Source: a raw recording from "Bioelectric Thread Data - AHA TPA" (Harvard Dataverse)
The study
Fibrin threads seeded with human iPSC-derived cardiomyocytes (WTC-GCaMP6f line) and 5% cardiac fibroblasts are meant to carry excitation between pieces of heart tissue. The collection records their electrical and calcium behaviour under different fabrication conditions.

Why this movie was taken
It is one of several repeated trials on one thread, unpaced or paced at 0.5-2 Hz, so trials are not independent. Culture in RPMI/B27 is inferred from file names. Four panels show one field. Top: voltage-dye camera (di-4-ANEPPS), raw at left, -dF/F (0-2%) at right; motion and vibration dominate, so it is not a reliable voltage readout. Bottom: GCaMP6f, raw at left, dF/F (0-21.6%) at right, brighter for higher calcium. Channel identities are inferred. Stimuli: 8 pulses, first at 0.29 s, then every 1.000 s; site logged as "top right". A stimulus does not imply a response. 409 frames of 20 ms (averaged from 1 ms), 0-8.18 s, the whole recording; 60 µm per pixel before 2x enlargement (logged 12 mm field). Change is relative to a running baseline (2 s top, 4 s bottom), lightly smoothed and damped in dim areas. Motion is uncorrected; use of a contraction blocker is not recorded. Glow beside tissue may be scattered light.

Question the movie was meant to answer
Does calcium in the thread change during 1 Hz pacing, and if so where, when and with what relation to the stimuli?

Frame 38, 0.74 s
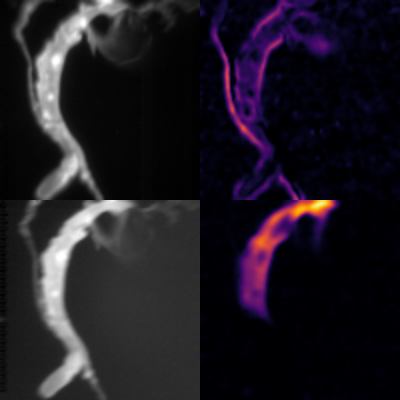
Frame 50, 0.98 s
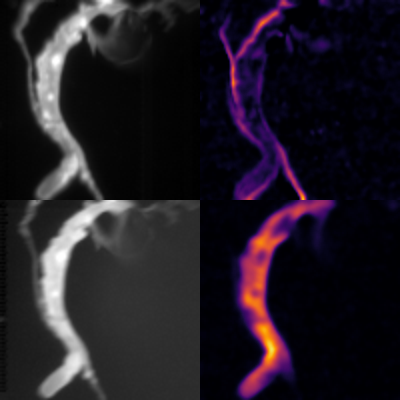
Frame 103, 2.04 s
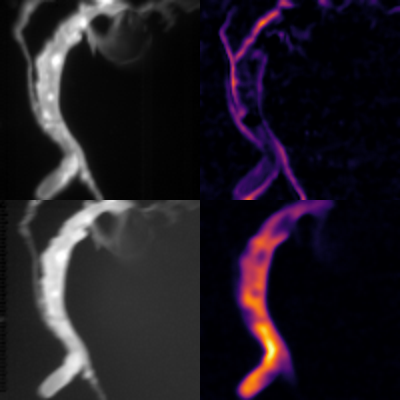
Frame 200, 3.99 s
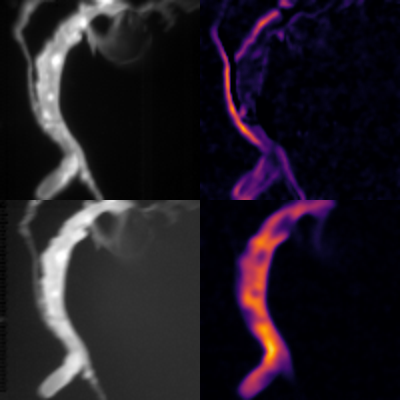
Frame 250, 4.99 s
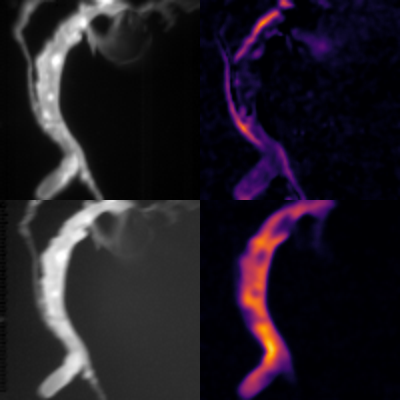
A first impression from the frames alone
A faint beat-locked signal inside the tissue moves down the thread in the dye channel, near or slightly ahead of the calcium front. Seen: besides the bright edges that betray movement, a weak fill of the thread interior changes place with pacing phase. It lies in the middle thread at 0.68-0.74, 2.79, 4.67, 6.78 and 7.70 s, reaches the narrowing at 1.86 and 5.83 s, and occupies the limb at 0.98, 4.99, 7.00 and 8.18 s. In several frames (4.67, 5.83, 7.70 s) it seems to extend as far as, or a little beyond, the calcium front. Known: di-4-ANEPPS fluorescence falls on depolarisation in the usual long-wavelength band, so -dF/F would rise, and voltage should lead GCaMP. Inference: real depolarisation may be hidden under the motion. Positive GCaMP bleed-through would have the wrong sign, and contraction should lag calcium. Local thickness, focus or rotation changes remain serious alternatives, so this is a lead and not a voltage measurement.

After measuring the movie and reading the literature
Hidden voltage-like wave leads calcium along heart thread
Once movement is corrected for, the dye camera that had been labelled unreliable shows a very small brightness change (about 0.3%) that travels down one heart-cell thread on every beat and rises most steeply about 50 milliseconds before the calcium signal, as the cells' electrical signal should.

The decisive tests, a contraction blocker, a ratio channel and 1 ms data, are not available here. One available test was mixed: in unpaced movie 002, movement starts after the dye signal in 6 of 10 windows, with it in 2 and before it in 2. The conclusion is therefore strong for a travelling signal and inferential for voltage.

An impulse running along heart tissue should depolarise each stretch, then raise its calcium, then shorten it. The first reader suspected that the dye camera holds the first step beneath its moving edges. Fitting brightness and displacement together leaves a signal of 0.15-0.49% in all 12 windows, about five times that at a wrong period. It moves from top to limb at 11.9 mm/s, with calcium at 11.7 mm/s. Its steepest rise precedes that of calcium in 419 of 420 beat-window pairs across five paced movies, against 34-39% by chance, with a median of 49 ms in the main movie. The foot leads by only one or two frames, and the cameras may differ by up to 12 ms, so part of the 49 ms is probably the slow rise of GCaMP (inference).

Could movement or processing make it? A movie containing only the measured in-plane movement, noise and 8-bit coding gives 0.03-0.08%, against 0.24-0.48%; another detrending changes little. Lengthwise strain during the upstroke varies in sign while the dye step is positive in 10 of 10 windows. The side strand is silent; the lower tail is not, but carries calcium signal. Focus and rotation cannot be excluded.

The signal narrows with pacing rate in 9 of 10 windows. In movie 002 one spontaneous beat begins mid-thread, and the dye wave begins there too and spreads both ways, steepest before calcium in 16 of 16 windows. That is one beat. There the half-rise of movement comes later at every window, and the trace dips below baseline during contraction, so durations are contaminated.

I take the upstroke as depolarisation (about 85%). All movies share one preparation. Voltage leading calcium is textbook biology, and its recovery from moving tissue is established. The nearest opened paper maps both in blebbistatin-treated tissue, with a 7.7 ms delay and about 39 cm/s. The record shows no such traces, and I found no paper. What is left is practical: in this thread the dye channel seems usable for activation timing, and it suggests that conduction of about 1.2 cm/s, below the 3.7-24 cm/s in other fibrin microthreads, is slow at the electrical stage.

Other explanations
1. Contraction artefact through thickness, focus or rotation (about 10% as main cause of the upstroke). For: beat-locked; paced displacement alone explains R2 0.48-0.60; movement onset in 002 is not cleanly later; out-of-plane changes cannot be simulated here. Against: in-plane motion yields 0.03-0.08% only; same sign at all windows although displacements and strains differ in sign. Probably right for part of the decay.
2. Passive pre-stretch by already contracting tissue (about 2%). Right sign. Against: present at the origin of the spontaneous beat; strain is negative in 6 of 10 windows during the upstroke.
3. GCaMP bleed-through (under 1%). Would give negative -dF/F following calcium; calcium explains R2 0.02-0.26 with the wrong sign.
4. Camera offset (under 2% for the 49 ms lead). Offset 1-12 ms; could absorb part of the foot lead.
5. A fast calcium-dependent optical change. d(calcium)/dt gives R2 0.69-0.94, calcium plus derivative 0.94-0.97. A slow indicator driven by depolarisation gives the same, so this is not separable here.
6. Processing. Linear detrending in place of the 2 s baseline leaves amplitude and timing at 4 of 4 windows, so the baseline is not the source. 20 ms averaging limits timing to about a frame; the clipped, smoothed colour panel was not used.

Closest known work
Nearest, opened: PMC13710728 (passages read): human engineered heart tissue, simultaneous voltage and calcium; action potential leads calcium by 7.7 ms, about 39 cm/s, rate-dependent shortening. Same order and rate effect. Differs: blebbistatin, RH-237/Rhod-2, far faster conduction, shorter delay, 1 ms frames.
PMC6004416 (passages read): stem-cell cardiomyocytes on fibrin microthreads, Fluo-4 conduction 3.7 cm/s (day 7) to 24 cm/s (day 21). Same scaffold kind; calcium only in the passages read. Here about 1.2 cm/s.
PMC10952556 (passages read): review; tracking plus ratiometry recovers action potentials from contracting hearts, and steepest upstroke survives motion better than repolarisation. Same principle; no ratio here.
PMC9830584 (passages read): voltage and calcium recorded in sequence, with mechanical waves, in hiPSC-CM layers.
PMC6224482, PMC7264405 (abstracts only): numerical tracking reduces motion artefact in optical maps.
Left as new: only that this dataset's dye channel, for one fibrin thread, yields such a wave, with its speed and one mid-thread focus.

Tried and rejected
- Single-beat lag with a search window of -200 to +150 ms: biased towards positive; rerun symmetric with a random-time null.
- Running 002 through a 1 s beat average: it holds one beat; replaced by single-beat analysis.
- Clipped colour panel as a measure: hides negative values.
- Camera sync from thread windows: calcium contaminates displacement there; only the side strand is used.
- Claim that movement simply follows the dye signal in 002: onset test mixed (6 later, 2 equal, 2 earlier of 10); narrowed to half-rise.
- Peak-speed timing of motion in paced trials: scattered.
- Calcium velocity in 028 (18.9 mm/s, r=0.43): calcium steepest-rise time wraps round the short period at the lower end (inferred), not used.
- Lower tail as cell-free control: it has calcium signal.

